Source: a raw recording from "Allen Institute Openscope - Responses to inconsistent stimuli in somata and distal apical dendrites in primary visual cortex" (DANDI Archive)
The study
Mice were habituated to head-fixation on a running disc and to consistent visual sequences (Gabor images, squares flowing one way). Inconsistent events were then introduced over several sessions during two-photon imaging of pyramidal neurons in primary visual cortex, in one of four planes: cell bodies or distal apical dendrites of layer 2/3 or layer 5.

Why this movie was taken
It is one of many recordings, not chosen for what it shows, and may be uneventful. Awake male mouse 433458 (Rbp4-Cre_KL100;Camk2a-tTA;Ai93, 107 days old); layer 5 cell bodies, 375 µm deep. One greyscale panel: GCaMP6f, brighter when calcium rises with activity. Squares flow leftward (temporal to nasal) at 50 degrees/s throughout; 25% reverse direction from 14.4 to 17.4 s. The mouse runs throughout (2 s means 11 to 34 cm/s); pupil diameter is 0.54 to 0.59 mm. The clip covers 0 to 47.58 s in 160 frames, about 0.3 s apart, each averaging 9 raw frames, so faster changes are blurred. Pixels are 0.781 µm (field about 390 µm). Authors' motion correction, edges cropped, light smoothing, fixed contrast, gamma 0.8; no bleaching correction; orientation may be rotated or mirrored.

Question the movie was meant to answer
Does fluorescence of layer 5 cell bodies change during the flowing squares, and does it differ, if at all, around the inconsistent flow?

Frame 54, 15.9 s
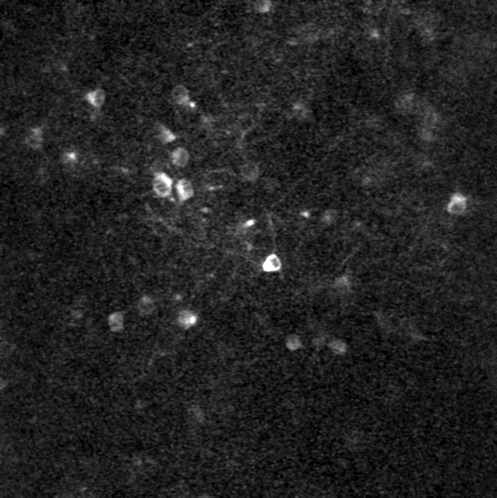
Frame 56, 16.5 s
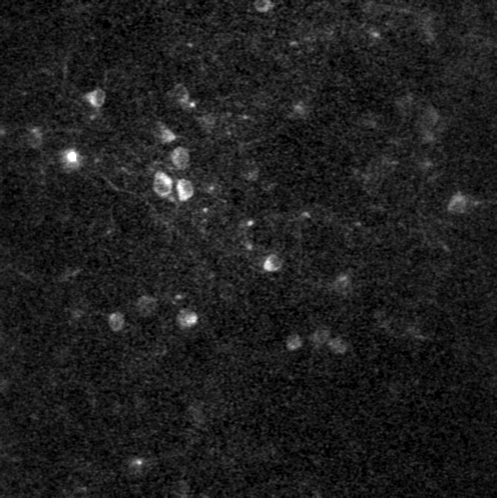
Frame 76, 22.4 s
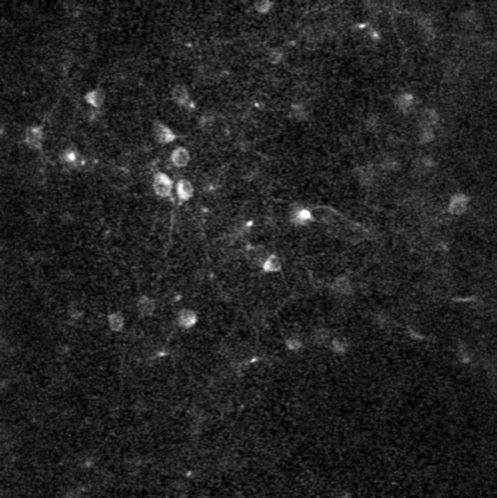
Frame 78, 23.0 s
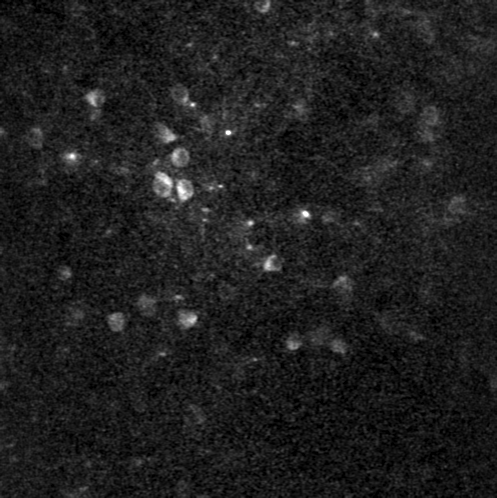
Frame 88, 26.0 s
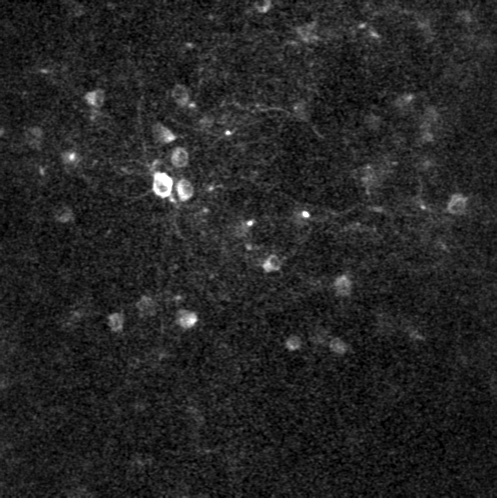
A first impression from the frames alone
A normally invisible soma between the lower pair appears during reversed flow and stays lit for several seconds. The notes do not describe this cell. Seen: the gap between the lower pair is nearly empty in most earlier sheets. A third rounded soma is present at 16.2 to 16.5 s, about 2 s into the reversal. It is clear at 18.9, 20.3 and 21.5 s and weak by 23.0 s. Its neighbours hardly change, so a general focus shift is less likely. Known: one short GCaMP6f transient normally decays within about a second or two, so roughly 5 s suggests repeated firing. Inference: it could be a cell with a slow response to the reversal or its end. It could equally follow the slower running, or be an out-of-focus cell active by chance. Fainter hints near 36.5 and 39.8 s mean it may not be unique to the reversal.

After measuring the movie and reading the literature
Dim neuron fires once just after flow reversal
A faint but always visible layer 5 neuron gave one brief calcium flash about a second after the moving squares returned to normal; what is probably the same neuron gave three clear flashes in two later clips, all before the reversal, so a response to the reversal is not shown.

The decisive test, aligning this neuron to every reversal in its session, cannot be run on these clips. What follows rests on one reversal here and one in each of two later sessions.

The observation concerns a faint cell body between two brighter neurons in layer 5 of mouse visual cortex. The first reader thought it was normally invisible, appeared while a quarter of the moving squares reversed, and stayed lit for about five seconds.

The cell and its brightening are real; most of the rest is not. The soma is faintly visible throughout. One clear calcium transient begins near 17.7-18.0 s and peaks at 18.3 s (z = 13.6), after the reversal ended at 17.4 s; within the reversal a single frame stands out weakly. It halves in 0.6 s, with a time constant of 1.0 s, inside the range of nine other transients in the field. A tail of about a tenth of the peak persists to about 23 s, and is larger than in eight of those nine, so a few later spikes are likely. Movement or focus change is unlikely by in-plane and image-similarity proxies; averaging nine frames could not create the event.

Does it follow the reversal? Two later sessions show a faint soma at the same place in the same three-cell arrangement, probably the same neuron. Of four clear transients in the three clips, none falls within a reversal, one falls within 3 s after, and three precede it. Random timing would put at least one of four in that 3 s about 23% of the time. Against this reading, session 4 has a weak rise in the 2 s after reversal onset (5.9% of windows as high). Population events show no significant excess in five flow movies, though one other animal had 42 in the 3 s after against 24 expected (8% of windows).

Running or arousal is an open alternative. In session 3 both transients fall in the two running bouts, but speed shows no relation in the other two clips. Pupil size correlates in this clip (rho 0.57, p 0.04) but not significantly in the others. The suggested link to slowing is wrong in sign.

The team's analysis paper reports that layer 5, unlike layer 2/3, showed no significant response to counter-flow onset (PMC10860604). Layer 5 transients with and without visual stimulation or running are established (PMC6974354).

Seen: one transient just after the reversal. Inferred: an ordinary sparse event (about 84%). Untested: its cause, and a session 1 response to flow resuming.

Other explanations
(a) Response to the reversal or its end, about 7%. For: latency 0.9 s after the end, weak frame 56, weak session 4 onset rise. Against: 0 of 2 later clips have a clear event from onset to 3 s after the end; mean z in the 3 s after is -0.44 and -0.69. Population: none of 5 flow movies significant, but one other animal (rec_15962824) had 42 events in the 3 s after against 23.7 expected (8% of windows as high), while session 4 had 6 against 14.0 expected. The team reports no significant L5 response to counter-flow onset.
(b) Running or arousal, about 8%. For: in session 3 both clear transients fall in the two running bouts (r = 0.88 with speed, circular p = 0.04, the minimum possible) and population events follow speed (r = 0.74); the main event is in a 32 cm/s bin. Pupil rho 0.57 here (p 0.04), 0.26 and 0.36 in sessions 4 and 3 (p 0.125 each). Against: speed r = 0.13 in this clip and 0.04 in session 4; the pupil range here is only 0.54-0.59 mm, and several covariates were tried. The first reader's slower-running version is contradicted: the peak comes as speed rises 23 to 32 cm/s, before the 11 cm/s bin.
(c) Axial motion, registration or bleed-through, about 1%: neighbours flat at 18.3 s, footprint centred on the middle soma.
(d) Five seconds of strong sustained firing: not supported by tau 1.01 s; a few later spikes in the small tail are likely.

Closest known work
Nearest: PMC10860604 (opened in part), same dataset and stimulus; L5 somata show no significant mean response to counter-flow onset. Differs: population means at onset, not one cell or reversal end. What is left as new: nothing established, only an untested single-trial event after reversal end. PMC10192216 (opened in part): same recordings, selected example traces. PMC6974354 (opened in part): calcium transients of V1 layer 5 neurons in darkness and visual stimulation, still or running, with activity increased by both; mainly GCaMP6s and gratings. PMC11281783 (abstract only): locomotion-linked cholinergic input enhances layer 5 responsiveness; bears on the running rival only.

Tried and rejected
First crop too low; repeated. Phase correlation between sessions replaced by image cross-correlation (0.87) plus the three-cell layout. First version of this report called the later sessions flat around the reversal; window tests show a weak, non-significant session 4 onset rise, now reported. The pupil correlation, first left aside, was tested with circular shifts. Not possible here: alignment to all reversals of the session, full-rate traces, direct axial-motion measurement.

